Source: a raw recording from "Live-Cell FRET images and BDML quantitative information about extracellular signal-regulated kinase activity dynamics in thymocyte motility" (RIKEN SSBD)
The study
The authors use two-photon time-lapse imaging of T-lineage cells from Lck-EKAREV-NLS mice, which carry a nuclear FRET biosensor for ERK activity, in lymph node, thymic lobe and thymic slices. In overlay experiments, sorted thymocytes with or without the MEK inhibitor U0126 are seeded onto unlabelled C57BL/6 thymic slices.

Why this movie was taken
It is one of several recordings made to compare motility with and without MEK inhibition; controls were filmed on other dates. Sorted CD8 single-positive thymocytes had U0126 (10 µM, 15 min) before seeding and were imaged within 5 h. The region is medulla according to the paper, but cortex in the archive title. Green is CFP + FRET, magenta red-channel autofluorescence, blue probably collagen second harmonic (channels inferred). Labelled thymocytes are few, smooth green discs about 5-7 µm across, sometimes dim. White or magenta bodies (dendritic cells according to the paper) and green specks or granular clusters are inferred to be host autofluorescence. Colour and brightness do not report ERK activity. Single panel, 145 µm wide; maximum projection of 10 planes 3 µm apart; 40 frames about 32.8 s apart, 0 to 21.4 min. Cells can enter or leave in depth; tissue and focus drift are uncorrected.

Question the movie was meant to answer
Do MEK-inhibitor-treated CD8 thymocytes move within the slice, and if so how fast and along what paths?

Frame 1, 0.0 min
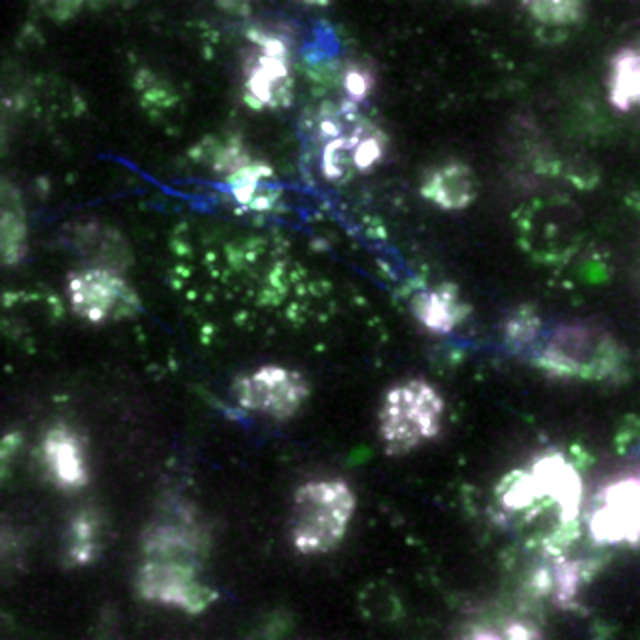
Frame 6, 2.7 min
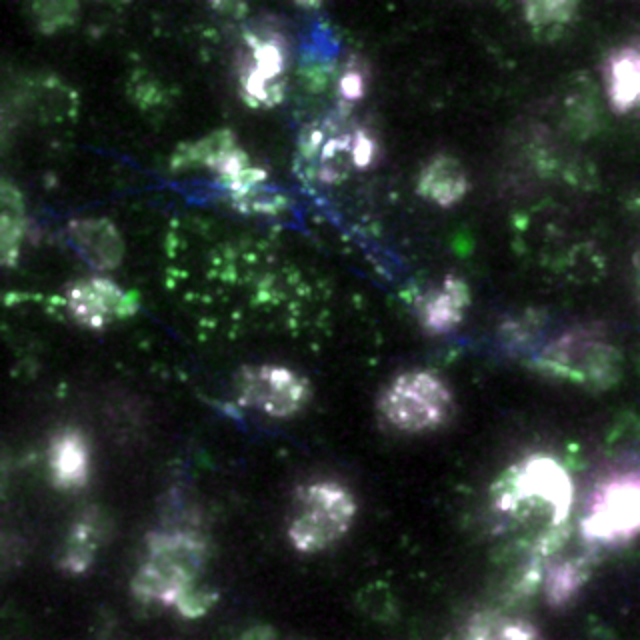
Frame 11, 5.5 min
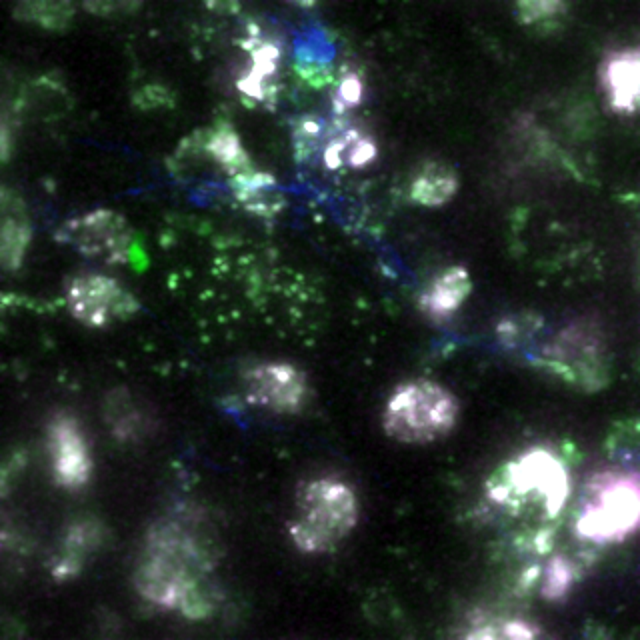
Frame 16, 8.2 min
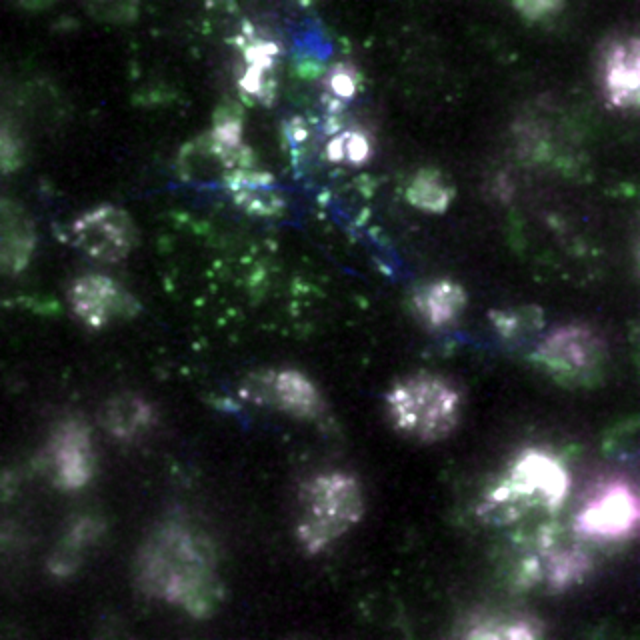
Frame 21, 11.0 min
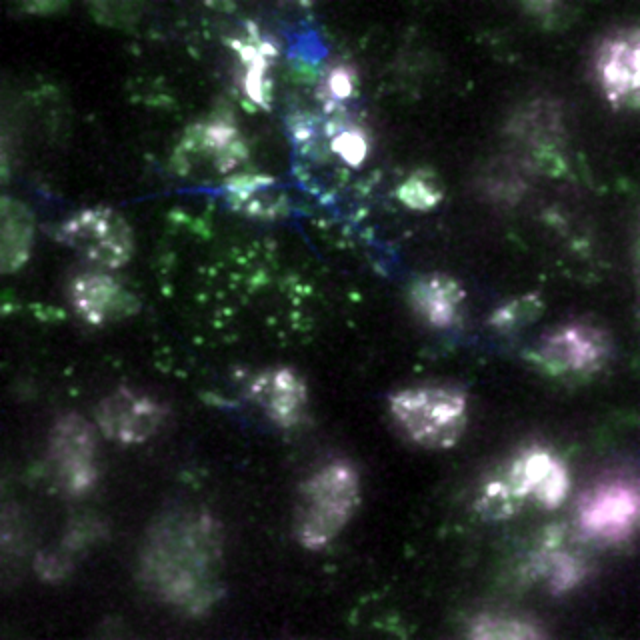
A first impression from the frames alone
Bright arc and its neighbour close up into one compact body. A bright curved arc partly surrounds a dim space of about thymocyte size at the start, weakens by about 1 min, and forms again by 4.4 min. Arc and adjacent bright body then face each other as two halves with a thin cleft (6-8 min) and become one compact body by about 9-12 min. Thymic macrophages continually clear dying thymocytes, so closure around an unlabelled cell or merging of large phagolysosomes is plausible, and would be a rare view of such an event in unlabelled host tissue. Two overlapping bodies rotating or sliding in projection could look similar.

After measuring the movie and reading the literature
Glowing arc meets its neighbour, then separates again
In one living slice of mouse thymus, one pair of very bright, naturally fluorescent masses came together over about seven minutes, looked like a single blob for about five minutes and then came apart in the flattened image, which cannot tell whether they belong to one cell, two overlapping cells or a cell closing around another.

Thymic slices contain host phagocytes bright with their own fluorescence. In one place in one movie, a curved bright mass approaches a compact one. The first reader proposed enclosure of an unlabelled thymocyte or fusion of phagolysosomes. The tests that would decide, single planes and labels for membrane, macrophage and thymocyte, cannot be run on this file, so cause and cell identity stay open.

The approach itself is real. Peaks are 7.9-8.9 um apart in frames 1-5, 3.4 um at frame 17, and one in frames 18-24. Drift is at most about 1.1 um, and the gap halves relative to a neighbour. The arc's early fading exceeds the 22-25% loss of bright area in two nearby bodies, but focus may contribute.

The first reader stopped before the pair came apart. Connection is high in 10 of 10 frames 17-26 and lower in 14 of 14 frames 27-40. Lasting fusion or enclosure is therefore poorly supported in this single event. Two cautions apply: the strict split counter did not list the reopening, and the left partner is not followed reliably after frame 31.

A bent link joins the two parts in 7 of 7 frames 10-16, which favours one cell folding. Yet a control pair was as well linked in frames 1-5 and briefly at frame 23, so links in projection are not specific. The dim space is brighter than the dark right-hand side but no brighter than haze above, and dimmer than haze at left in 5 of 9 frames. It could be cell body, overlying haze or an unlabelled cell. Corrected colours converge during contact and differ again at parting; this fits overlap but does not exclude partial mixing.

Maximum projection could create the joining and parting from two bodies at different depths, and clipping makes frames 19-24 look solid. Reshaping of one phagocyte is the leading guess (about 48%), with overlap close behind (about 35%).

The same closure was not found in 0 of 3 other movies, though simpler joining and parting was counted in all three, one too noisy to trust. Nothing here tests the inhibitor.

The source paper masks these bodies, and no passage read reports their motion. The nearest opened work, PMC3660248, shows labelled thymocytes dying in contact with or inside labelled phagocytes in 31 of 31 cases. What is left as new is one ambiguous sequence, of low interest.

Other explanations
(a) Two bodies passing at different depths: about 35%. For: a 30 um maximum projection can produce joining and parting unaided. Against: bent link and matched curvature, neither decisive. Untested without planes. (b) Closure around an unlabelled thymocyte: about 8%. For: dim space of about cell size; phagocytes engulf thymocytes in slices (PMC3660248, PMC6957271). Against: no enclosed dim disc remains in frames 18-24, and the pair parts in this 1 of 1 event; clipping could hide a disc. Needs planes and a thymocyte label. (c) Fusion of phagolysosomes or vacuole collapse: about 7%. For: background-corrected red/green ratios converge from 0.97 vs 1.07 (frames 1-13) to 0.98 vs 0.97 (14-18) and 0.91 vs 0.91 (19-24), as mixing would. Against: they differ again, 0.77 vs 0.89, in 25-30, with parting. Only unclipped edge pixels count and boxes overlap, so colour is not decisive. (d) Drift, focus, clipping alone: about 2%. Focus may aid the early fading, clipping hides the seam; measured drift does not explain the approach.

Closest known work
Nearest opened: PMC3660248 (passages): two-photon thymic slices, labelled thymocytes in intimate contact with or enclosed by LysM-GFP phagocytes at death, 31 of 31; here neither partner is labelled and no death or enclosure is shown. PMC6957271 (passages): death in contact with or inside phagocytes, same kind of slice. PMC6277225 (passages): source; same bodies called dendritic cells, dynamics not reported in passages read. PMC7614509 (abstract only): germinal-centre tingible body macrophages stay put and move processes. PMC3265176 (abstract only): phagocytosed rod material gives lipofuscin-like autofluorescence in culture. Left as new: only one unlabelled joining-and-parting sequence, of uncertain identity.

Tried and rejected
Drift and field dimming as full explanations. My earlier argument that retained colour difference excludes mixing is withdrawn: after background correction the ratios converge in frames 14-24. My earlier argument that the dim space must be cell body is withdrawn: surrounding haze is as bright. Automatic granule detection often locked onto the arc edge; the granules seen by eye remain untested. Merge/split counts mix real changes with threshold flicker. Volume conservation cannot be tested because of clipping.

